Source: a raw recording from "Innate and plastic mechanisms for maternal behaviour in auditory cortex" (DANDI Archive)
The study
The authors image calcium in excitatory or inhibitory neurons of the auditory cortex of female mice while playing pure tones, pup distress calls, or calls morphed to be faster or slower. They ask how much cortical sensitivity to pup calls is innate and how experience with pups and oxytocin shape it.

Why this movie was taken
It is one of many recordings, not selected for its content and possibly uneventful. NV32, a virgin female co-housed with a mother and litter, was tested for retrieval every 12 h and imaged at baseline and after first retrieval; this session is 48 h after first retrieval. Pup calls with changed inter-syllable intervals were played; the session label contains 71b, listed as a prototypical call, but sound times are not stored. Two-photon imaging in vivo, one grey panel: excitatory neurons carry a calcium indicator (type not recorded) and brighten as calcium rises with firing. Raw frames 12-245 of 2020, at 3.9 frames per s (0.256 s apart), 0-59.14 s. Running mean of 3 frames (0.8 s) and slight smoothing blur brief events; contrast fixed; no motion or bleaching correction. Scale and orientation unknown.

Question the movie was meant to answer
Do excitatory neurons change brightness while tempo-morphed calls are played, and if so which ones, when and how strongly?

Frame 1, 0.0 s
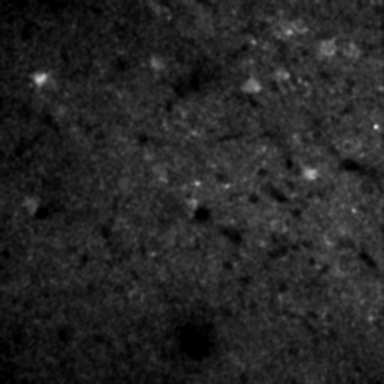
Excitatory neurons of the auditory cortex lie here among their own axons and dendrites, with the indicator turning spike-driven calcium entry into fluorescence. Spikes open voltage-gated calcium channels; calcium jumps quickly and the signal then clears over one to a few seconds, depending on the indicator, so a responding soma should brighten fast and fade more slowly. In awake rat auditory cortex, sounds strongly drive fewer than 5% of neurons at any instant [PMC2214813]. The experiment asks whether changing the gaps between pup-call syllables alters which cells fire, in a virgin female that began retrieving pups 48 h earlier. Cortical inhibition and oxytocin are thought to shape that tuning [PMC8387235].

At this moment most of the population appears to be near resting calcium. Only about ten somata stand out from the diffuse neuropil, several as faint rings, as expected when the indicator is kept out of the nucleus. A few are brighter and more filled, including a star-shaped cell; they could be firing, expressing more indicator, or chronically calcium-loaded, and one frame cannot separate these. Small bright points are probably neurites cut across. The dark round and elongated gaps are probably blood vessels, which carry no indicator. No response can be judged yet; this is the starting reference.

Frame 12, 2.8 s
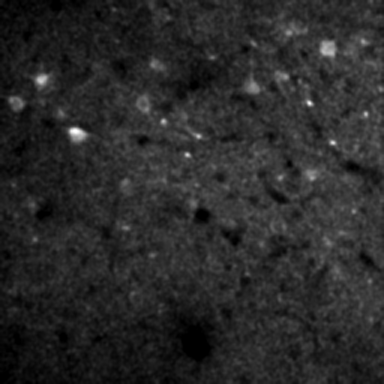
Several excitatory neurons fire one after another while most of the population stays near rest. The upper soma, faint at the start, fills with calcium by 0.5 s, peaks near 1.0 s and then decays, still above its starting level at 2.8 s: probably a short burst followed by calcium clearance. A second, previously undetectable soma on the opposite side appears at 1.0 s and is still climbing at 2.8 s. That rise is too long for the averaging alone, so it probably kept spiking. A nearby ring-like soma joins by 2.3 s, and another by 2.8 s.

Small points and a short neurite also light up around 2.8 s, probably dendrites or axons of active cells, some with somata outside this plane. The pyramidal-shaped cell with its apical dendrite barely changes, which argues against the whole plane shifting. The staggered onsets could reflect different syllables, local recurrent activity or spontaneous firing; without sound times, none can be assigned to a call.

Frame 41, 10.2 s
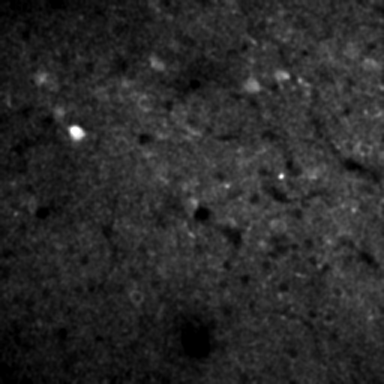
Firing passes between individual cells, and their calcium signals last very different times. The ring-like soma that was starting at 2.8 s is strongly active by 4.1 s, with a neurite lit at its lower pole, probably from spikes spreading into it. It peaks near 4.6 s, has lost half its rise by about 6.1 s and is nearly at rest by 8–9 s, which fits a burst followed by clearance. The star-shaped neuron runs down over the same seconds, as if it has stopped firing.

The compact soma that was still climbing at 2.8 s does not simply clear. Its calcium wavers until about 5.6 s, rises abruptly by 6.4–6.7 s and stays near its ceiling through 10.2 s. That plateau outlasts ordinary clearance, so it probably keeps spiking. Starting from an undetectable level, it cannot owe this brightness to expression or fixed calcium loading. Another soma peaks between 7.4 and 7.9 s, and a neurite beside it lights up at 9.0 s. One small point, active at 4.1–5.4 s, flashes again at 10.2 s. Call-driven, recurrent or spontaneous activity could each explain this staggering.

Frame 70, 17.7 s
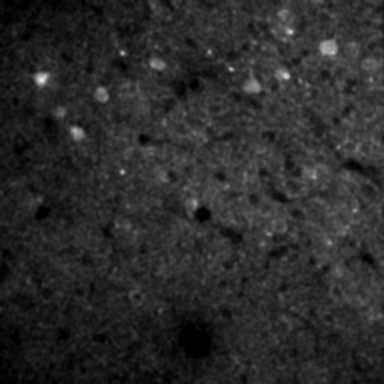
Activity spreads to more excitatory neurons, and several fire in separate bouts. The compact cell's plateau ends by 12.8 s; its calcium falls further by 13.8 s, is high again at about 14.8 and 16.4 s, then drops. A soma near it appears at 11.5 s, fades almost to rest by 15.5 s and returns, peaking near 16.9 s. Across the field, the upper soma that fired in the first second, and had been back at rest since about 8 s, lights up at 12.8 s, declines and rebounds at 16.6 s. Such rebounds imply new spiking, since clearance alone only lowers calcium and the tissue hardly moves here.

The closest coincidence comes between 13.3 and 14.8 s. The star-shaped neuron climbs from 13.6 s with its proximal dendrites lit, the compact cell turns upward, and the ring-like soma with a lower-pole neurite, already active at 4.6 s, fires again. A ring-like cell at the upper edge and a faint central soma rise with them. The ring-like soma has faded by 17.7 s. Shared sound drive, a recurrent network event or chance overlap could each bring these cells together.

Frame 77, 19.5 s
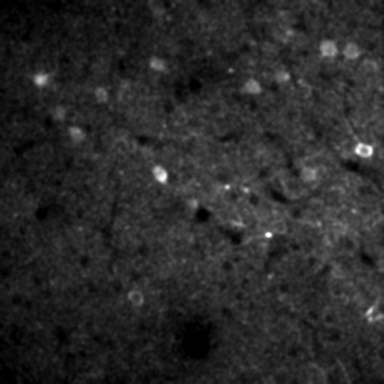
A new set of excitatory neurons fires within about a second, while the previous set finishes clearing. A central filled soma, barely above rest until 18.4 s, begins to rise by 18.7 s and is strong by 19.5 s. A ring-like soma at the far edge does the same, reaching its peak near 19.5–19.7 s with a thin process lit and its nucleus dark, so the calcium signal fills the cytoplasm that holds the indicator. Several bright points and short neurites light up in the same second, probably dendrites or axons of active cells.

The large round vessel, the central vessel and the elongated gaps keep their positions and outlines across this change, and the tissue moves by far less than a soma width. Entry of new cells into the imaging plane is therefore unlikely; calcium entry explains the burst better. The right-hand cell of the upper pair is only starting to brighten at 19.5 s. The compact cell has meanwhile run down to its lowest level since the first second, and the star-shaped neuron dims slowly, both as expected when spiking stops. Shared input could recruit these scattered cells together, but no call can be assigned.

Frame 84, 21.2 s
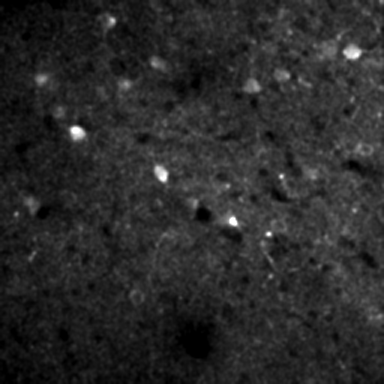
The recruitment that began near 18.7 s becomes the widest of the movie so far, with several excitatory neurons firing one after another. The right-hand soma of the upper pair is dim at 19.5 s and peaks by 20.5 s. The compact cell roughly triples its signal between 19.5 and 20.2 s, a new bout after its long decline. The neuron beside the left round vessel lights up with a process over 19.7–20.5 s and has lost half its rise by about 21.2–21.5 s, a brief burst. A small soma beside the central vessel follows, rising from 20.2 s to a peak at 21.0 s, and the uppermost soma climbs from 20.2 s and is near its peak at 21.2 s.

The edge ring-like soma meanwhile halves in about 0.8 s, which fits clearance after a short burst. The central filled soma dips after 20.2 s and turns up again by 21.2 s, so it probably spikes a second time. Two neighbouring somata near the upper pair barely change, and the vessels hold still, which argues for cell-specific firing over movement. The order could reflect spread through local connections, input with different delays, or chance; no call can be tied to it.

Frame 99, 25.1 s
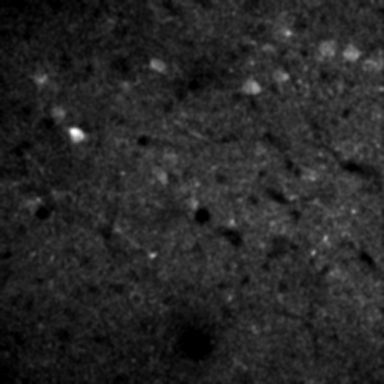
Neighbouring excitatory neurons fire in sequence, then clear their calcium. The central filled soma is still strongly loaded at 22.0 s, when the cell touching it begins to brighten. That second cell peaks at 22.5 s, as the first already fades, and both are nearly at rest by 25.1 s. The round vessel and dim soma beside them barely change, so this is probably spiking followed by clearance. The second cell takes about 2 s to lose half its signal, so either this indicator reports clearance slowly or a few late spikes prolong it.

The upper pair behaves similarly: the right-hand soma declines while its left-hand neighbour climbs to a peak near 23.3 s, then fades. Adjacent cells may share input or excite each other, but separate responses remain possible.

The compact cell stays bright throughout. It was dim only seconds earlier, so continued firing explains this better than a high resting signal. The uppermost soma and the small soma beside the central vessel lose half their signal in about 2 s while keeping their place, as expected of clearance after their bursts.

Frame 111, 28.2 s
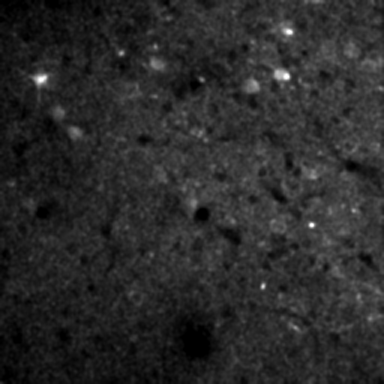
Firing passes to a new set of excitatory neurons while the previous ones clear their calcium. A small upper soma rises by 25.6 s. The star-shaped neuron follows at 26.1 s, peaks around 26.6–27.1 s and is only slightly dimmer at 28.2 s. A thin process below it lights up by 26.6 s, probably a dendrite filling with calcium as spikes spread into it. That slow decline suggests several spikes or slow clearance.

The filled soma near the star-shaped neuron, probably the one that stayed bright in the last note, fades steadily over 3 s while its dim neighbour holds constant. This favours clearance after sustained firing over a high resting signal. The upper-right pair also dims. A further soma, weak until 27.1 s, climbs sharply by 28.2 s beside a cell that barely changes, so its response looks cell-specific.

Two bright points and some neurites appearing from about 26 s could be active processes or tissue entering focus. No call can be matched to this sequence.

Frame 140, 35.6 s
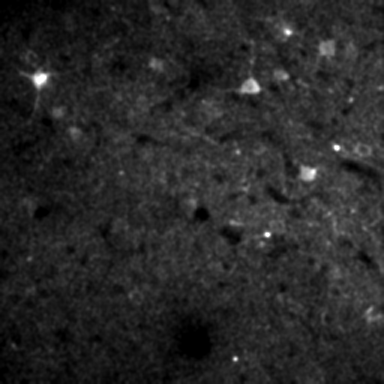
Three excitatory neurons now carry high calcium together after a run of mostly separate responses. The compact-looking cell at the upper right that rose by 28.2 s peaks near 28.7 s and has lost half its rise by about 30.5 s. By then the ring-like soma with the lower-pole neurite, at rest since its bout near 15 s, fires again; it peaks near 32.3 s and is almost at rest by 35.6 s. A long thin neurite running past the central vessel lights up for about a second around 31.7 s, probably an active dendrite or axon. The compact cell below the star-shaped neuron flares briefly near 30.7 s. The square left-hand cell of the upper pair peaks near 33.3 s and then clears, and a small upper soma rises after 33.3 s and stays high.

Between 35.1 and 35.6 s the pyramidal cell brightens sharply, with its apical dendrite and a side process lit, probably by spikes spreading from the soma. The star-shaped neuron rebounds with its dendrites, and a soma across from them becomes strong. The dim neighbours and round vessel hold steady, which favours real firing. Shared sound drive, recurrent input or chance overlap could explain the coincidence.

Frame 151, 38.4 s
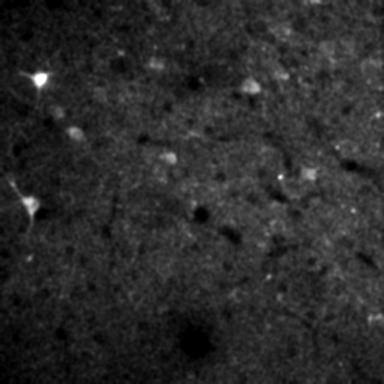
The neurons that coincided at 35.6 s now diverge: two clear their calcium, one stays loaded, and others are recruited. The pyramidal cell and the soma across from it peak together near 36.1 s, then fade over about 2 s. The pyramidal cell's apical dendrite dims with it, and several bright points fade alongside, as expected when spiking stops and pumps remove calcium. The star-shaped neuron dips slightly by 36.9 s but recovers by 37.9 s, so it probably fires again.

A ring-like soma appears near 36.1 s and is almost gone by 36.9 s, while the filled soma near the star-shaped neuron brightens and stays raised. The sharpest recruitment comes last: a soma beside the left round vessel, faint until 37.9 s, lights up with processes at both poles by 38.4 s. The vessel keeps its outline, which favours a burst spreading into the dendrites. A central soma also emerges. Other vessels change shape, so small depth shifts may alter fainter cells.

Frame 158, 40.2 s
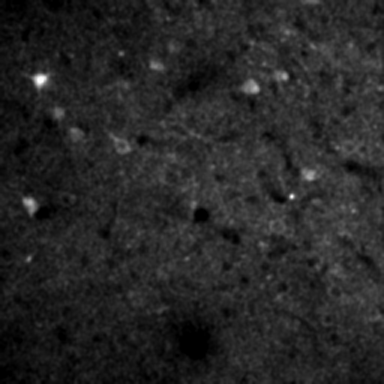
The neuron beside the left round vessel completes a calcium transient, and its dendrites clear before its soma. Soma and both processes peak near 38.7–38.9 s; the processes have lost half their rise within about half a second, while the soma takes about 1.4 s and is clearly dimmer by 40.2 s. Thin processes have a high surface-to-volume ratio, so calcium that entered with the spikes can be pumped out faster there; in cortical neurons spines clear about twice as fast as their parent dendrites, partly for that reason [PMC2034355]. The tissue stays still over these two seconds, so loss of focus is a less likely cause. The soma's brightest part may be clipped, which would exaggerate the difference somewhat.

The central soma and the compact cell near the star-shaped neuron also dim, probably through clearance, while the latter's usually steady neighbour brightens slightly. The star-shaped soma dims only slightly and stays loaded. The ring-like neuron that fired briefly near 36.4 s brightens again from 39.7 s, with a process lit, and is still rising at 40.2 s; its return in the same place points to new firing.

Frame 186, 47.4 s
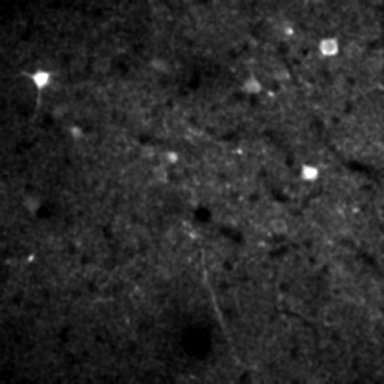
Several excitatory neurons fire in separate bouts, and the most active shift from one cell to another. The compact cell near the star-shaped neuron starts rising by 41 s, is strongly loaded at 42.5–43.8 s with a short process lit, then decays over about 3 s. That fits a burst or short spike train followed by clearance. The star-shaped neuron does the reverse: its calcium runs down until about 43.8–44.6 s, then surges by 46.1 s and fills its proximal dendrites, probably through renewed spiking. A small upper soma fires from about 44 s.

Across the field, the soma that had fired with the pyramidal cell rises steeply between 45.9 and 46.6 s and is already easing down at 47.4 s, a sharp burst and not a slow climb. The square, ring-like soma rises modestly to 43.0 s, dips, and fires much harder by 47.4 s. The soma beside the left vessel drifts back toward rest over the whole interval.

The steady vessels favour real firing in these cells. A long thin neurite emerges from 46.8 s and is clear at 47.4 s, along the course that lit up near 31.7 s; its return while the tissue is still steady points to activity in that dendrite or axon. No sound can be assigned.

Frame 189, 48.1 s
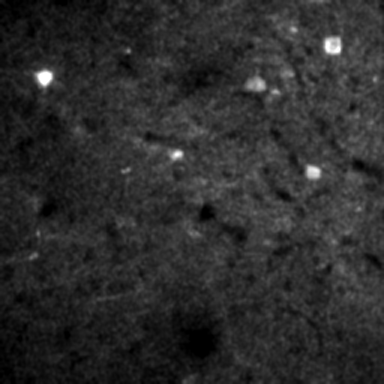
The brain slides sideways by about a third of a soma width between 47.4 and 48.1 s, perhaps as the mouse shifts its body, and this complicates what each cell seems to do. The star-shaped neuron keeps a strongly loaded soma, yet its dendrites nearly vanish, and the pyramidal cell broadens; motion within the averaging window smears thin structures, and some change of depth may add to it. Somata and vessels share the displacement, so it belongs to the tissue. The long thin neurite, already fading by 47.9 s, is gone at 48.1 s. It lit up before the slide began, so activity still best explains its appearance, while its loss may combine clearance with movement.

The small central soma is the clearest new firing: it rises from 47.1 s, before the slide, and peaks at 47.9 s, staying bright. The square, ring-like neuron peaks near 47.6 s and is only beginning to dim. The soma across from the pyramidal cell falls steadily, continuing a decline that started before the movement, so clearance is likelier there than loss of focus.

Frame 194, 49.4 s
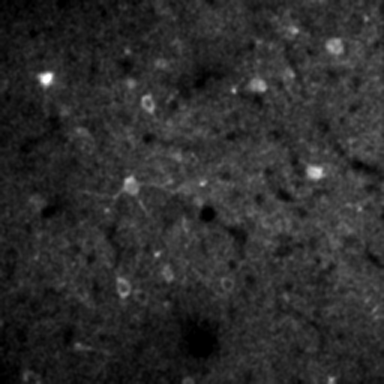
A group of excitatory neurons appears within half a second as the brain reaches its largest sideways displacement, so movement and firing are hard to separate. A multipolar neuron with several dendrites and a group of ring-like somata below it emerge at 49.2 s and sharpen by 49.4 s; a small change of depth may have brought them into view, or they may be firing, perhaps along with whatever moved the animal. The ring-like soma above them is better resolved: it lies where the neuron with the lower-pole neurite fired three times earlier, so it is probably that cell starting another burst. Dark nuclei show only that the indicator is excluded there.

The elongated vessel near the central soma shortens at the same time, which supports some change of depth. The small central soma had already lost about half its signal by 49.2 s, and the square, ring-like neuron has halved since 47.6 s; both declines are at the pace of earlier clearance. The soma across from the pyramidal cell holds partly loaded, from slow clearance or continued firing.

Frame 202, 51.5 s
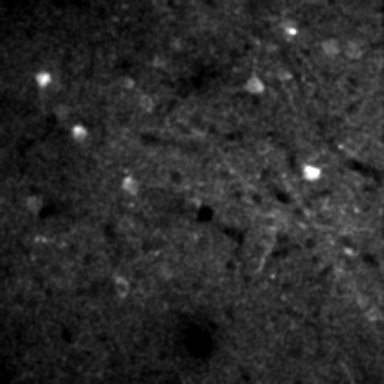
The tissue slides part of the way back while several excitatory neurons fire or clear. The ring-like soma above the multipolar neuron peaks at 49.9 s and has lost half its signal by 50.9 s, the course of a short burst. The multipolar neuron's dendrites, still sharp at 49.7 s, are mostly lost by 50.4 s although its soma persists; fast dendritic clearance and movement would look alike. The somata below it also dim, but at different rates, which a common loss of focus would not predict by itself. The pyramidal cell regains its triangular soma and a thin apical process by 51.5 s as the displacement shrinks.

The soma near the elongated vessel at the right climbs between 49.7 and 50.5 s and stays high, which suggests sustained spiking. The compact cell below the star-shaped neuron, at its floor until 50.7 s, rises steeply through 51.5 s while the star-shaped cell changes little. A burst is the likeliest cause. A small upper-right cell also brightens gradually over about 2 s, probably through repeated spiking, although its outline changes slightly.

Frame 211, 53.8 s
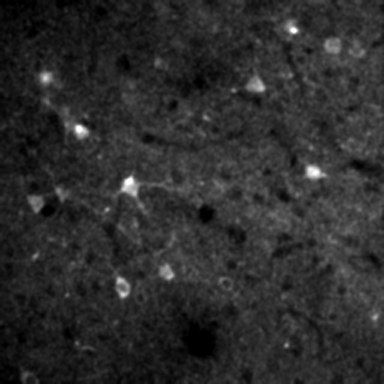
A group of excitatory neurons lights up between 53.3 and 53.8 s as the brain slides sideways again, by a smaller amount than before, and both movement and firing probably contribute. The multipolar neuron roughly doubles its signal and gains several dendrites, a filled soma and small ring-like somata appear below it, and a soma and processes emerge beside the left round vessel, whose outline becomes rounder. That outline and the surrounding tissue pattern differ from earlier, so the depth has probably changed a little. Yet the multipolar cell and the ring below it were already visible and dim, and they brighten far more than most neighbours, as firing with calcium spreading into dendrites would produce.

The compact cell that rose steeply by 51.5 s peaks near 52.0 s and is still bright at 53.8 s, which suggests continued spiking or slow clearance. The star-shaped cell near it dims gradually from before the slide, consistent with clearance. The upper-right pair shows two weak bouts, the right-hand cell near 52.5 s and its square neighbour near 53.0 s. A lower-right neurite fades by 52.2 s, before the group appears.

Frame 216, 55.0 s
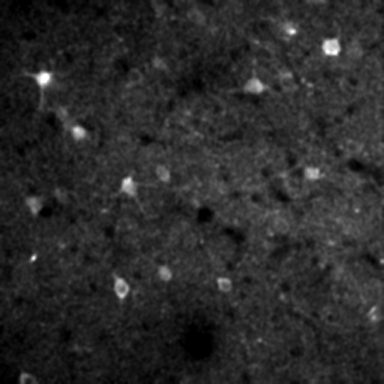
Firing passes to two excitatory neurons at the upper edges of the field as the multipolar group fades. The upper-right square soma is a dim ring until 54.0 s, then climbs to a strong, filled signal by 54.5–54.8 s and holds it, while its faint neighbour fades. Its position and size change little, so a burst is more likely than refocusing. The star-shaped cell, which had been dimming, rises from 54.3 s through 55.0 s as two processes light up, probably through renewed spiking that spreads calcium into its dendrites.

The multipolar neuron and the somata below it peak near 54.3–54.5 s and then decline at unequal rates: the filled soma loses half its signal by 55.0 s while the ring-like one beside it has barely dimmed. That fits clearance in individual cells better than a common loss of focus, although the tissue is still sliding back. A pale oval soma beside the multipolar neuron rises modestly from 54.0 to 54.8 s; it lies where the central filled soma fired near 20 s, so a weak bout is possible, as is a small shift. The neuron near the elongated right vessel dims gradually, consistent with clearance after its long bout.

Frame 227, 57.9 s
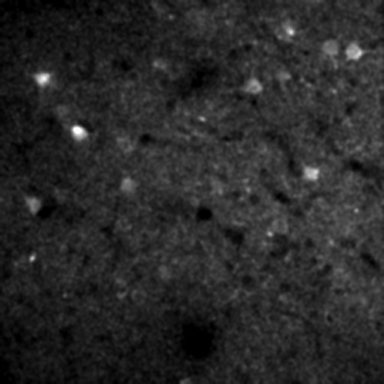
Firing passes between the two adjacent excitatory neurons at the upper right. The square soma that burst by 54.5 s fades mainly between 55.6 and 56.3 s and is only pale by 57.9 s. Its neighbour, barely visible at 56.8 s, brightens by 57.3 s and is strong by 57.9 s with a short process lit. The first soma keeps its place and outline as the second rises, so spiking is likelier than refocusing. Shared input or coincidence could both explain the order.

The compact soma below the star-shaped cell rises again by 56.1 s and stays loaded, probably through a new bout. The cell near the elongated right vessel dips, then recovers by 57.3–57.9 s. The ring-like neuron that fired near 36 and 40 s brightens weakly again around 57 s and fades.

The ring-like somata below the multipolar neuron fade from 55.0 to 56.5 s while the tissue holds nearly still, and the pale oval one is nearly lost by 56.1 s, so clearance probably accounts for most of this. The multipolar neuron holds until about 56.6 s, then dims as the brain slides further back and a dark curved vessel emerges, so clearance and movement may both act on it.

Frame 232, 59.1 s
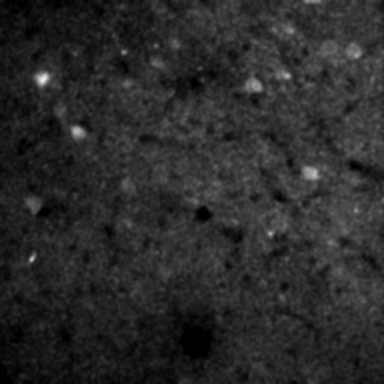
The two neurons with the clearest recent bouts now wind down. The soma below the upper-left cell loses calcium steadily from 58.1 s while keeping its outline, and the upper-left cell stays loaded, so clearance after spiking is likelier than a general loss of focus. The second soma of the upper-right pair fades mainly between 58.1 and 58.6 s and its short process disappears. That fits a burst of about a second, though its already pale neighbour dims a little too.

The brain continues to slide back toward its earlier position. The curved lower-right vessel becomes clear by 58.6 s, and bright points emerge near the top as the small ring-like somata below vanish, so a small change of depth may accompany it. The pale multipolar soma between the left and central vessels also fades, for either reason. A small soma beside the steady upper cell brightens by 58.6 s, perhaps through new firing, but drift could reveal it.

Over the minute, individual neurons probably fired in sparse, staggered bouts; without sound times, none can be called sound-driven or tempo-sensitive.

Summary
Excitatory auditory cortex neurons turn spikes into calcium entry, which the indicator reports; pumps then clear it, here with isolated signals halving in roughly 1–2 s. Most of the population stayed near rest for the minute while individual cells brightened in sparse, staggered bouts. Single somata rose by 1.0–4.6 s, and the compact cell below the star-shaped neuron held a plateau from 6.7 to about 11 s. Several cells rose together at 13.3–14.8 s. The widest recruitment before the large movements came at 18.7–21.5 s, when about seven scattered cells fired in turn in a still plane; the cell touching one of them followed at 22.5 s. The pyramidal cell, the star-shaped cell and a third soma were high together at 35.6 s, then diverged. A neuron beside the left round vessel lit its soma and two processes at 38.4 s. The star-shaped cell surged again at 46.1 s, and the upper-right pair brightened in turn at 54.5 and 57.9 s. The brain slid sideways, by over a third of a soma width, at 47.4–49.2 s and less at 52.5–53.8 s, probably with some change of depth; a multipolar neuron and its neighbours appeared each time, through movement, firing or both. By 59.1 s most cells were again dim, with a few still loaded.

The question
The movie answers this partly. Many excitatory neurons clearly change brightness, probably by firing. The clearest, in still tissue, are the upper-right pair (left cell near 1, 12.8, 16.6, 23.3, 33.3 and 43 s; right cell at 20.5 s), the compact cell (repeated bouts, longest 6.7–11 and 20–25 s), the star-shaped cell (14.6, 26.6–30, 35.6–40 and 46–47 s), the lower-pole ring cell (4.6, 14.8 and 32.3 s), two touching central cells (20–22.5 s), the pyramidal cell (36 s) and the neuron beside the left vessel (38.7 s). Peaks were roughly two- to eightfold above the preceding level, a rough figure because the brightest cells are clipped and the true background is unknown, so no ΔF/F is given. Changes after 47.4 s are less secure. The movie cannot show whether calls, or their tempo, drove any response: sound times are missing, no bout can be aligned to a syllable, and spontaneous firing or movement-related activity remains possible. There is also no comparison across tempos here.

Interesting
1. Neighbours sometimes brighten in sequence: the touching central cells (20–22.5 s) and the upper-right pair (20–23 and 54.5–57.9 s). Local coupling or shared input with different delays could do this, but over the first 46 s neither pair rose together more than chance, and the second central cell also fired alone at 34, 38.4 and 47.9 s. Confidence in coupling is low. Analysis of the full recording, then paired recording or single-cell optogenetic stimulation, would test it.

2. A few cells fire far more often than the rest, notably the compact, star-shaped and square upper-right neurons, with eight to ten peaks each. In a clip from the same mouse and apparently the same field 24 h earlier, cells in the matching places again fired repeatedly. They could be a highly excitable subset, or cells whose indicator shows spikes especially well. Confidence that they are consistently active is fairly high; why is open. Imaging in silence and with sound, with a structural marker and targeted electrical recording, would separate these.

3. In the neuron beside the left vessel, processes halve in about 0.5 s and the soma in about 1.4 s (38.7–40.2 s), with the tissue still. Faster clearance in thin dendrites is the likeliest cause. Confidence is moderate, because the soma's peak may be clipped and only one event was seen. Fast volumetric imaging with a calcium-insensitive second label would decide.

